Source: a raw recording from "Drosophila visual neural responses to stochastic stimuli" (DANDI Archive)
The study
The authors manipulate ion channel expression in single neuron types of the living fly's motion-detection circuit and ask how the timing of excitatory and inhibitory inputs relates to the speed tuning of the direction-selective T4 (light-edge) and T5 (dark-edge) cells.

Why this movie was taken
The collection records visual responses of individual cell types in control and manipulated flies. Here a female overexpresses the potassium channel slowpoke in Mi1, an excitatory medulla input to T4. One grayscale panel shows Mi1 axons in the optic lobe with GCaMP6f (brighter when calcium rises; excitation 930 nm). The clip runs 0 to 59.69 s: 195 frames, each averaging 4 raw frames (about 0.31 s per frame at the stated 13 Hz; the series header says 3 Hz, taken to be an error), so faster changes are blurred. Visual stimuli were used in the session, but what was shown during this clip, and when, is not stored. Stripes or uniform flicker are probably stray stimulus light. Frames appear already motion-corrected (possible jumps or black margins), with 1 px smoothing, fixed contrast, gamma 0.9 and no bleaching correction. Scale and orientation are unknown.

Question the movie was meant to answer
How does calcium in Mi1 axons vary over time and across the field during visual stimulation in a fly with this manipulation?

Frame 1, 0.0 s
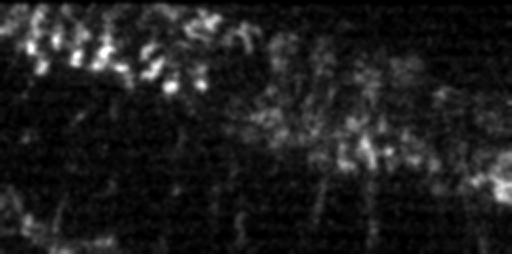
Mi1 neurons repeat once per column across the fly's medulla, each carrying one point of visual space. From other work, photoreceptor signals reach Mi1 mainly through L1, whose glutamate inhibits it; light silences L1, so Mi1 depolarizes, calcium enters its terminals, and acetylcholine excites T4 dendrites in layer M10. T4 compares this input with differently timed neighbours to detect moving light edges. Slowpoke is the BK channel, a potassium channel opened by calcium and depolarization together. Extra copies should repolarize Mi1 sooner, shortening or shrinking its calcium signal, and so might shift T4's speed tuning. This clip alone, without a control or stimulus times, cannot test that.

At the start, GCaMP6f reports very uneven signal among columns. Compact, regularly spaced swellings, probably the synaptic boutons of neighbouring Mi1 cells in one medulla layer, are bright on one side of the field, while the middle columns are dim and diffuse and one cluster at the opposite edge is bright. Faint thin processes leave the layer, probably the axon shafts joining Mi1's separate arbors. The bright boutons may hold more calcium, but they may also express more indicator or lie better in focus; only change over time will separate these.

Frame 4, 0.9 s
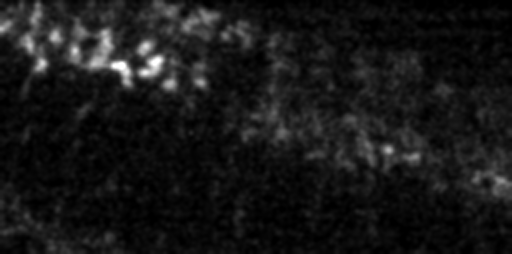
Calcium probably drains from most Mi1 columns here, while two columns brighten for reasons that stay unclear. GCaMP6f signal falls over 0.9 s across the middle columns and the far cluster, which loses about half, and the thin axon shafts and the processes beyond them fade too. On the brighter side, two adjacent groups of swellings, probably boutons of one or two columns, first dip or hold, then brighten from 0.6 s, while boutons on either side end dimmer than they began.

Bleaching cannot produce that local rise, and uniform stray light would not spare neighbours. However, bouton outlines on this side shift and change by 0.9 s, so tissue movement probably contributes to the brightening; calcium entering as L1 inhibition lifts locally remains possible. The wider decline begins before the outlines change. It probably reflects Mi1 repolarizing while pumps and exchangers remove calcium, slowed in the readout by GCaMP6f's own decay. Extra slowpoke could hasten repolarization, but this decline does not isolate its effect. At least part of the initial unevenness was therefore probably activity, not just expression.

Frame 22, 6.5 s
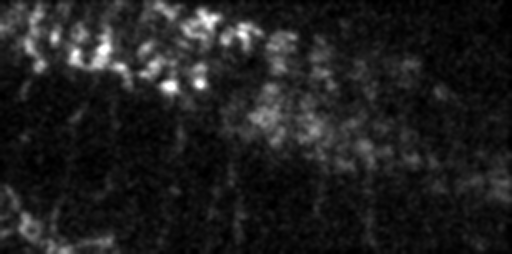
Activity has moved to different Mi1 columns, probably because the stimulus has begun to change. The two bouton groups that brightened at 0.9 s rise again at about 3.4 s, together with boutons near the bright edge of the field, then lose much of their GCaMP6f signal by 4.6 s and recover only partly. Two small boutons beside them instead nearly double from 4.6 to 6.5 s.

From about 5 s the background glow, probably stray stimulus light, becomes unsteady, and it is strongest at 6.5 s. Processes on the far side of the shafts, probably another Mi1 layer, rise from about 5 s, and between 5.5 and 6.5 s the upper boutons and nearer middle columns follow, with stacked arbors and shafts standing out. Brighter light probably lifted L1 inhibition, so calcium entered several arbors of the same cells. The glow is too weak to explain the bouton rise by itself, and the outermost edge boutons stay dim, which argues against a uniform gain in light; a slight focus shift could contribute. Slowpoke's effect remains inseparable from the stimulus.

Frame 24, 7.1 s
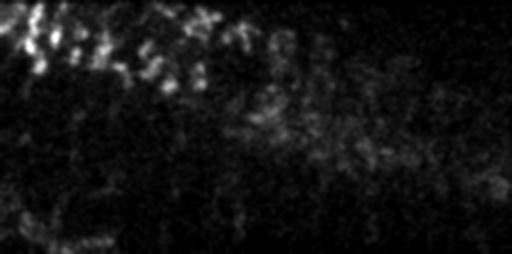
Mi1 activity reverses within 0.6 s as the light probably dims: calcium drains from the columns that had just risen, while columns near the bright edge of the field take it up. GCaMP6f signal falls in the upper boutons and middle columns from 6.5 s, and the two small boutons, still bright at 6.8 s, dim clearly by 7.1 s. The processes beyond the shafts fade too, supporting the earlier idea that different arbors of Mi1 cells rise and fall together. Meanwhile the boutons of an edge column, and a neighbouring one, brighten, mostly after 6.8 s.

The background glow, probably stray stimulus light, drops to about a third of its 6.5 s level over the same two frames. That loss is too small to explain the bouton dimming and cannot explain the edge rise, and bouton outlines persist. L1 probably released more glutamate as the light fell, so Mi1 repolarized. The edge columns may view a region that brightened instead, or may be released from inhibition arising in their surround. Added slowpoke could hasten the fall, but GCaMP6f's own decay, known to take a few tenths of a second, limits how fast it can appear.

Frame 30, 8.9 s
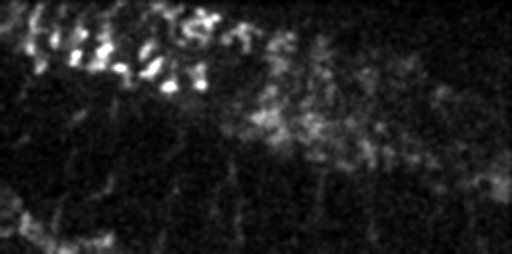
Mi1 columns switch again, abruptly: calcium jumps across much of the array while it falls in the outermost edge columns. The two small boutons had already climbed by about half between 7.1 and 8.3 s, with the probable second layer rising alongside, before a slight dip at 8.6 s. Then, within one 0.3 s frame, the small boutons, their neighbours and the middle columns brighten, the nearest middle columns by about 80%, while the outermost edge boutons lose about a third of their GCaMP6f signal. This reverses the change at 7.1 s in largely the same columns.

The background glow, probably stray stimulus light, steps up by 8.6 s, one frame before the boutons respond. Brighter light therefore probably lifted L1 inhibition for the larger group. The edge group may view a region that darkened, or may receive inhibition recruited through its surround when the light rises. Most boutons keep their outlines, so a tilt in focus explains this opposition poorly. The far cluster also ends slightly brighter. Any slowpoke effect stays unresolved.

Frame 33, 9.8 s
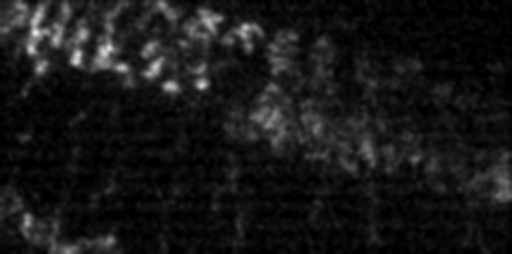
The calcium rise in the main group of Mi1 columns ends within about a second, and not all at once. The elongated boutons lose GCaMP6f signal by 9.2 s, while the two small boutons beside them hold until then and fall over the next two frames. This lag suggests that neighbouring columns are released at different times, through different local stimulation or different response speeds. Middle columns dim too. The edge boutons sink further at 9.5 s and regain a little by 9.8 s, while the far cluster roughly holds.

Softer outlines at 9.5 s suggest brief movement, but the boutons are well defined yet dimmer at 9.8 s, so calcium probably did fall. The background glow, probably stray stimulus light, sinks from its peak to an even level over the same frames, so L1 inhibition probably returned. The response may also have faded under lasting light: in other work, Mi1 calcium jumps when light comes on and decays to a plateau within 2 s (PMC6845231). Extra slowpoke could steepen such a fade, but nothing here separates these causes.

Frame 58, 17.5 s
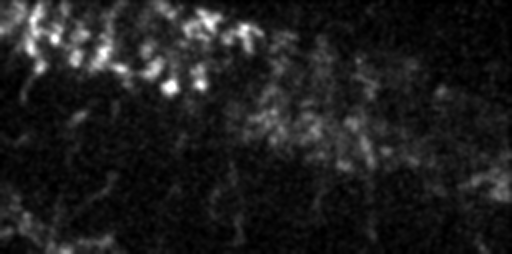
Mi1 calcium drops to a lasting low under steady light, and returns when the light begins to change again. From about 10.5 s the middle columns, far cluster and second layer fade. They stay mostly low until about 15 s, apart from a brief middle-column rise at 12.0 s, with the second layer often near half its 9.8 s level. Bouton outlines distort at 11.1 and 11.4 s, so movement deepens the start of this low, but it cannot explain its length. The background glow, probably stray stimulus light, is even meanwhile, so Mi1 probably receives little new ON drive.

The elongated boutons regain GCaMP6f signal by 12.0 s and are bright from 13.5 s. The small pair joins them near 14 s, dips at 15.1 s, then peaks around 17.2 to 17.5 s as the elongated ones dim. Because both groups were bright together, a simple handover between columns is unlikely. From about 15.4 s the second layer and far cluster recover, with the middle columns and arched upper boutons following by 15.7 s, as the glow starts to fluctuate. Wider L1 disinhibition by changing light fits best. Slowpoke's contribution remains unresolved.

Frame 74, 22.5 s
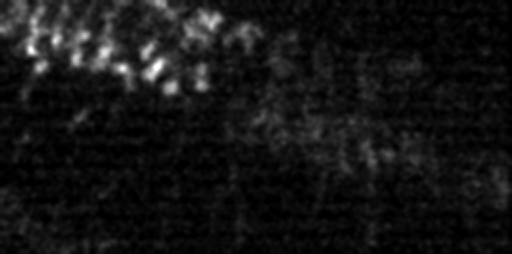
Calcium drains from most Mi1 columns as the light settles, while the elongated boutons stay active. GCaMP6f signal in the middle columns fluctuates, dipping at 19.1 s and rising at 20.0 s, most strongly nearest the bright boutons. It then falls between 20.3 and 20.9 s, together with the far cluster and the probable second layer, which loses about half its signal in 0.6 s. All three remain faint at 22.5 s. Outlines soften at 20.6 and 21.5 s, probably through movement, but the signal stays low when the main boutons regain their shapes, so lost calcium is the likelier cause. The background glow, probably stray stimulus light, becomes even from about 20.3 s, as it did at 10 s. L1 inhibition probably returned across these columns, or their responses adapted.

The two small boutons weaken after 20.0 s and are lowest at 21.5 s. They recover with their elongated neighbours at 22.2 s, then drop back by 22.5 s while the elongated ones stay brighter. Refocusing after the smear may explain part of this shared recovery, since the glow does not change. Slowpoke could speed any of these falls, but its effect is not separable.

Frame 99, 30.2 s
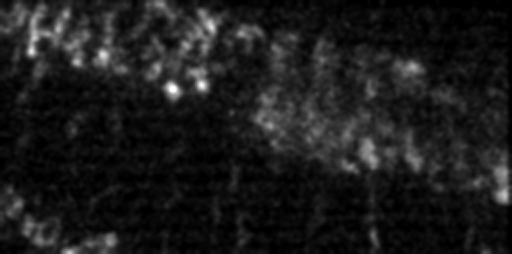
Calcium builds again in the two small boutons and through much of the Mi1 array when the light resumes changing, but the latest change mixes activity with movement. These boutons and their elongated neighbours are bright at 23.1 s, then low by 23.7 s. The probable second layer stays dim until 24.6 s and nearly doubles by 25.2 s. From about 25 s the background glow, probably stray stimulus light, is unsteady again, repeating the alternation of steady and fluctuating light, each lasting about 5 s.

The small pair climbs unevenly, with peaks near 26.2, 27.1 and 28.9 s, as the upper boutons and nearest middle columns also strengthen. Bouton shapes are largely preserved at these peaks, so L1 disinhibition letting calcium enter is the likely cause. The elongated boutons recover less, so neighbouring columns still differ.

By 30.2 s the small pair stays bright while the elongated boutons weaken and change outline. Across the array, middle and far columns brighten, and discrete boutons and a shaft emerge from diffuse signal. A tilt in focus probably contributes alongside calcium. Slowpoke's effect cannot be isolated.

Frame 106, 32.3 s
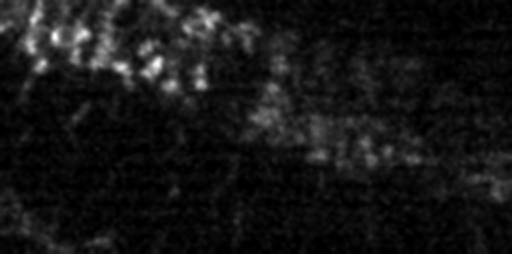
The medulla shifts back through the focal plane while Mi1 activity also changes, so calcium is only part of this handover. From 30.8 s the elongated boutons regain a defined outline, and by 31.4 s a hooked neighbour and a thin process beside the edge columns have emerged. Meanwhile the far cluster and discrete middle boutons fade. New shapes appearing as others vanish suggest a tilt, so the opposite pattern at 30.2 s probably owed much to focus. The probable second layer loses about half its GCaMP6f signal by 31.1 s and stays low. The background glow, probably stray stimulus light, is even again from about 30 s, so this layer may truly be losing calcium, as in earlier steady periods.

The small pair loses signal between 30.8 and 31.4 s and stays weaker through 32.3 s. Its left member remains compact, so returning L1 inhibition or adaptation may have let calcium fall, though it could also have slipped partly out of focus. From 31.4 s outlines are steadier, and the edge boutons brighten by 32.3 s while their hooked neighbour barely does, a better candidate for local calcium entry. Slowpoke's effect remains unresolved.

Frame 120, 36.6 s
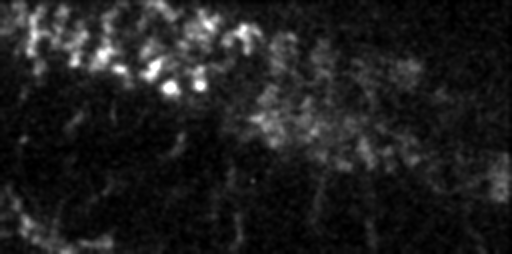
Calcium rises in the main group of Mi1 columns after a low, as the light begins to change again. Through 33.8 and 34.5 s the small pair, middle columns and probable second layer are dim while bouton outlines distort and soften, so movement probably contributes to that low. By 35.1 s the small pair and elongated boutons regain nearly their 32.3 s shapes but carry more GCaMP6f signal. The pair dips from 35.7 to 36.3 s, then is brightest at 36.6 s, when the arched upper boutons are also strong.

The background glow, probably stray stimulus light, rises by about half at 35.1 s, drops briefly at 36.0 s and returns at 36.3 s, one frame before the main boutons peak. It is too weak to explain their rise, so brighter light probably lifted L1 inhibition and depolarized these cells. The outermost edge boutons, bright at 33.8 s, are low by 36.6 s, again opposing the main group as at 8.9 s, though changing outlines leave focus as a partial rival. The middle columns, far cluster and second layer return too. Slowpoke evidently does not abolish these responses; whether it shortens them remains unknown.

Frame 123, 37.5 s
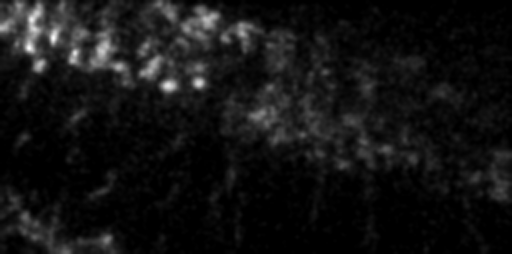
Calcium falls in the main group of Mi1 columns, mostly in one step, while edge columns escape. The small pair and elongated boutons keep high GCaMP6f signal through 37.2 s, then dim clearly by 37.5 s, along with the arched upper boutons, nearest middle columns and far cluster. Their shapes are largely preserved, so movement explains this fall poorly. Near the edge of the field, the outermost boutons brighten or hold, again opposing the main group as at 7.1 s, although some edge outlines shift.

The background glow, probably stray stimulus light, falls from 36.9 s and nearly vanishes by 37.5 s. Its loss is too small to account for the bouton dimming, but the shared timing favours a stimulus change over spontaneous adaptation: the light probably dimmed for these columns, L1 inhibition returned and Mi1 repolarized. Slowpoke could hasten repolarization, but GCaMP6f and frame averaging hide its speed.

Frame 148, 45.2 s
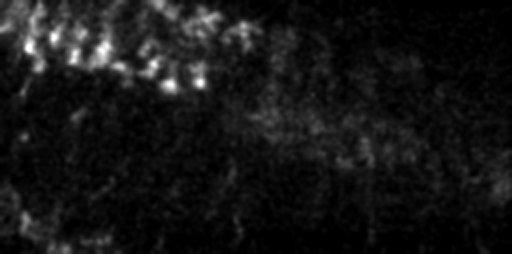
Mi1 activity in the middle columns fades once the light becomes steady, while columns on the brighter side follow different schedules. In the last fluctuating light, the small pair, upper boutons and nearest middle columns rise at 39.4 s, one frame after the background glow, probably stray stimulus light, brightens. At 40.0 s calcium probably rises more widely: discrete middle boutons and the far cluster gain GCaMP6f signal, although sharper detail in the middle suggests better focus too. By 41.2 s most of these fade, and a hooked bouton appears beside the elongated ones, as in the 31.4 s tilt, so movement probably shares in this drop. The glow is even from about 40 s, however, and the second layer stays low afterward, as in earlier steady periods.

The hook has gone by 42.8 s, yet the pair is still weak and recovers only by 45.2 s, as the glow becomes unsteady. The elongated boutons and their neighbours toward the edge are already strong by 43 to 44 s. This suggests local calcium entry on separate schedules, though no change in the glow explains it. The middle columns and far cluster stay faint, from less input, adaptation or tilt. Slowpoke's effect remains unresolved.

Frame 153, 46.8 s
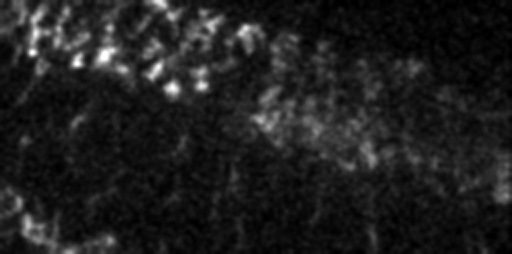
Calcium probably jumps across most Mi1 columns at the end of this interval, while the outermost edge boutons lose it and the medulla also shifts. From 45.5 to 46.5 s the small pair, the elongated boutons and two boutons nearer the edge lose GCaMP6f signal, mostly keeping their outlines, while the outermost edge boutons hold until 46.2 s and then dim. Returning L1 inhibition or adaptation could let calcium fall this way.

The background glow, probably stray stimulus light, is low until 46.2 s, then climbs through 46.5 to 46.8 s. Within the last 0.3 s, the nearest middle columns and far cluster gain nearly 80%, the probable second layer gains about 30%, and the boutons beside the edge brighten, while the outermost ones lose about a third. The same groups parted in the same way when the glow rose at 8.9 s, so brighter light lifting L1 inhibition is a likely cause. One edge bouton becomes a faint ring, however, and the middle columns sharpen, which calcium alone would not produce so quickly; a tilt therefore adds to the change. Slowpoke's effect remains unresolved.

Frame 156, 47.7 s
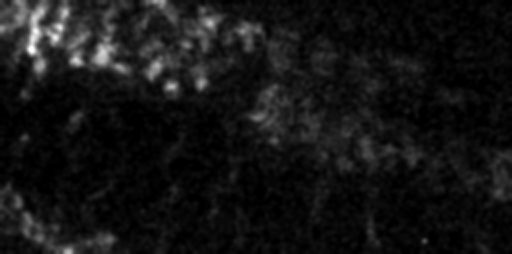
Calcium probably drains from most Mi1 columns while the outermost edge columns take it up, repeating the opposition seen at 37.5 s. The small pair dips by 47.1 s, then loses much more GCaMP6f signal by 47.4 and 47.7 s with nearly the same outline. The middle columns are still high at 47.1 s, then fall by more than half over the next two frames along with the far cluster, and the probable second layer weakens modestly. Meanwhile two stacked edge arbors brighten from 47.4 s.

The background glow, probably stray stimulus light, falls from 46.8 s and is lowest at 47.4 s, leading the fall in the middle columns. Its loss is too small to explain their dimming and cannot explain the edge rise. Dimming light probably restored L1 inhibition and repolarized these cells, although adaptation could add to the fall. The edge columns may view an opposite change, or may be released from surround inhibition. The middle arbors change texture and a thin edge process disappears, so tilt probably contributes there; the pair is the better evidence for falling calcium. Slowpoke's effect remains unresolved.

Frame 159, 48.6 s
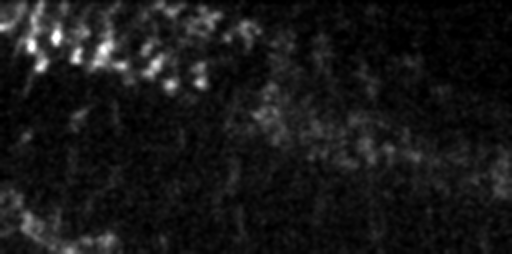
Calcium probably begins to rise again in several parts of the Mi1 array as the light recovers, but the edge columns also shift through focus. The background glow, probably stray stimulus light, climbs from 47.7 to 48.6 s. The probable second layer and far cluster gain GCaMP6f signal by 48.3 s, while the nearest middle columns rise only briefly. The small pair softens at 48.0 s, then regains compact outlines at 48.3 s, and its member nearer the middle columns ends slightly brighter than at 47.7 s. The adjacent elongated boutons gain signal from 48.3 s while keeping roughly their shapes, which fits calcium entering as L1 inhibition lifts. Part of the pair's recovery is probably refocusing after a brief movement.

Toward the edge, the stacked arbors break into compact, brighter boutons, and a thin process reappears below one of them by 48.6 s. Calcium alone would not redraw them this way, so the edge rise I described at 47.7 s may also have been partly tilt. Slowpoke's effect remains unresolved.

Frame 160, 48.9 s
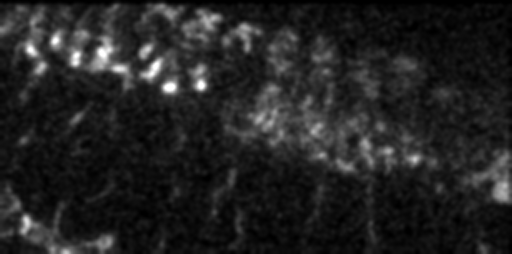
Calcium jumps across most of the Mi1 array within 0.3 s, with some movement alongside. The nearest middle columns and the far cluster more than double their GCaMP6f signal, both members of the small pair gain more than half with similar outlines, and the probable second layer strengthens. The background glow, probably stray stimulus light, has been climbing since 47.7 s and rises further here. Brighter light probably lifted L1 inhibition, depolarizing Mi1 in many columns together. The glow itself is far too weak to produce these gains.

At the opposite edge the outermost boutons dim while those beside them brighten, again parting the two groups as at 8.9 and 46.8 s. The middle columns also resolve into stacked arbors, thin shafts emerge beneath the layer, and the thin edge process fades, so a small tilt probably adds to the change. Because the main boutons keep their outlines, movement is the weaker explanation for their rise. Slowpoke's effect remains unresolved.

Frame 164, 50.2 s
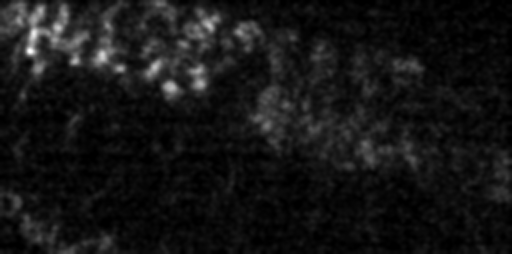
Calcium probably drains from most Mi1 columns in one abrupt step as the light settles, after nearly a second of sustained activity. The small pair keeps high GCaMP6f signal through 49.8 s, supporting calcium entry at 48.9 s, and the middle columns also hold despite shifting texture. By 50.2 s the pair, elongated boutons, upper boutons and middle columns all dim sharply, by roughly 40 to 50%. The pair and nearest middle arbor roughly keep their positions and outlines, so Mi1 repolarization is plausible.

The background glow, probably stray stimulus light, is strongest at 49.5 s and halves by 49.8 s, one frame before the boutons dim. That order suits dimming light restoring L1 inhibition, although adaptation may add to the fall. The outermost edge boutons instead brighten a little by 50.2 s into elongated, linked shapes, while those beside them dim. The probable second layer fades too, and its form changes, so tilt contributes. The far cluster was already fading from 48.9 s, perhaps for that reason. The drop is about as fast as GCaMP6f can follow, so slowpoke's effect stays hidden.

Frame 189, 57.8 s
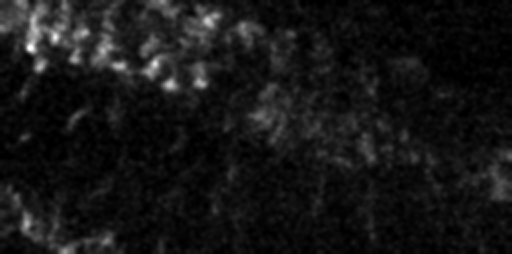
Mi1 columns on the brighter side stay active under steady light, and much of the array then responds in brief bursts when the light changes again. Between 50.2 and 51.4 s the linked edge shapes separate into compact boutons, as at 48.6 s, so refocusing probably adds to their brightening. They are strongest near 52.0 s and still strong at 52.6 s, alongside the upper and elongated boutons. That fits calcium entry, but the background glow, probably stray stimulus light, does not change, so no luminance step explains it. The middle columns rise only slightly and the probable second layer stays dim, as in earlier steady periods.

From about 55 s the glow fluctuates again. The second layer roughly doubles between 54.8 and 56.6 s, while the small pair and upper boutons brighten briefly at 55.4 s and again at 56.3 s, then weaken by 57.8 s. L1 disinhibition probably drives both, but the second layer holds its calcium while the boutons respond transiently, so Mi1 arbors do not share one time course. The strong late signal also argues against bleaching as the main trend. Slowpoke's effect remains unresolved.

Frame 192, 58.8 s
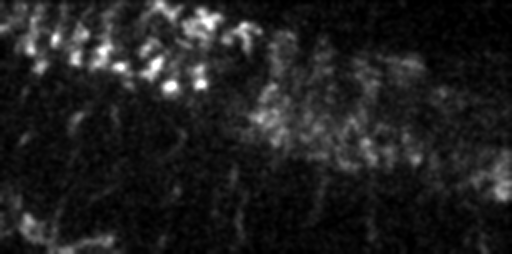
Calcium rises in the main group of Mi1 columns over about 0.6 s, after roughly a second of low signal ending at 58.2 s. The small pair gains GCaMP6f signal by 58.5 s and again by 58.8 s, with the elongated and arched upper boutons. Their positions and outlines largely match, so calcium entry is likelier than refocusing alone. The background glow, probably stray stimulus light, is low at 58.2 s and jumps about threefold at 58.5 s, so brighter light probably lifted L1 inhibition. The middle columns and far cluster rise too, most clearly by 58.8 s, although emerging arbors and shafts suggest that sharper focus helps.

The outermost edge boutons dim slightly at 58.8 s and the probable second layer, already strong, rises only a little, so added light on the detector is not the cause. Because the middle columns return with the main boutons, their faintness at 57.8 s was probably at least partly low activity rather than a lasting tilt. Mi1 still responds strongly after almost a minute despite extra slowpoke; without a control, any shortening remains unmeasured.

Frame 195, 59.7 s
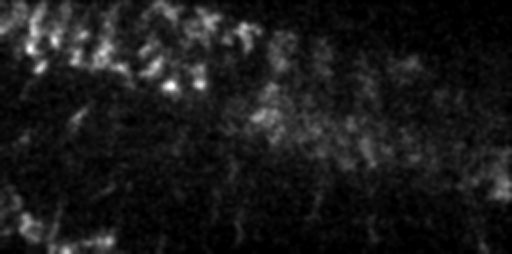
Calcium falls again in the main group of Mi1 columns, so the rise at 58.8 s is brief, while edge columns hold or gain. Most of the drop comes by 59.1 s, when the small pair, elongated boutons, upper boutons and middle columns all lose GCaMP6f signal with largely preserved outlines. The upper boutons nearest the pair keep fading through 59.7 s, but the pair's member nearer the edge recovers part of its loss. An edge column brightens at 59.1 s and stays strong, and the probable second layer holds, so uniform light loss or bleaching cannot be the whole cause. The background glow, probably stray stimulus light, falls from its 58.5 s peak, so returning L1 inhibition fits, with adaptation also possible; changing texture in the middle columns leaves some role for focus.

Across the minute, the light appears to alternate between about 5 s of steady and 5 s of fluctuating brightness, and much of the Mi1 array holds more calcium while it fluctuates. Main columns follow the brightenings within a frame or so and outermost edge columns oppose them, though tissue movement adds changes of its own. Responses persist despite extra slowpoke, but whether it shortens them needs stimulus times and control flies.

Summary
Mi1 repeats column by column across the medulla. From other work, light lifts L1's glutamatergic inhibition, so Mi1 depolarizes, calcium enters its terminals and acetylcholine excites T4. Slowpoke, a BK potassium channel, should repolarize Mi1 sooner.

The background glow, probably stray stimulus light, alternates between about 5 s of steady and 5 s of fluctuating brightness, with fluctuation from about 5, 15, 25, 35, 45 and 55 s. Mi1 follows this cycle. The probable second layer holds nearly twice as much GCaMP6f signal in every fluctuating period, and the small pair, upper boutons and nearest middle columns are also brighter on average. Within these periods, calcium in the main and middle columns tends to rise about one frame (0.3 s) after the light brightens and to fall after it dims, while the outermost edge boutons do the opposite. Clear cases are 6.5, 7.1, 8.9, 36.6, 37.5, 48.9, 50.2 and 58.8 s. Tissue movement adds to or mimics calcium changes around 0.9, 11.1, 30.2 to 32.3 and 46.8 s. Some bouton changes under steady light, such as the edge rise near 52 s, have no visible stimulus cause.

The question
The movie answers this partly. Calcium in Mi1 changes on two scales: brief rises and falls lasting fractions of a second to about a second, linked to brightness, and a slower elevation that lasts while the light fluctuates. It differs across the field, with main columns following the light, outermost edge columns opposing it, and the elongated boutons showing no average gain. Bouton shapes and tissue displacement are not locked to the light, so movement does not explain these links, although it affects single events. The glow only approximates the stimulus, whose pattern in each column is unknown. Without a matched control, and with GCaMP6f and frame averaging limiting speed, the effect of slowpoke is not answered.

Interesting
First, the outermost edge boutons lose calcium as the light brightens. They may view an oppositely changing region, or mainly receive inhibition from their surround. I am fairly sure of the opposition, because it recurs with the light, and unsure of its cause. Mapping receptive fields with small spots and full-field flashes would separate these explanations.

Second, the probable second layer stays elevated through each fluctuating period, while the main boutons respond in brief bursts. In other work Mi1 calcium decays to a plateau within 2 s of a light step (PMC6845231), so arbors might differ in adaptation or channel placement; this layer may instead belong to other columns. I am fairly sure of the cycle and unsure of the cause. Volumetric imaging of single labelled Mi1 cells, with tagged slowpoke and controls, would test it.

Third, the elongated boutons and small pair sometimes separate, as at 9.2 s and 43 to 45 s, but across the clip they tend to change together, without a consistent order. A moving border is therefore unlikely to explain them; local stimulation, adaptation or focus could. My confidence is low. Moving edges in known directions, with a calcium-independent red marker, would test it.

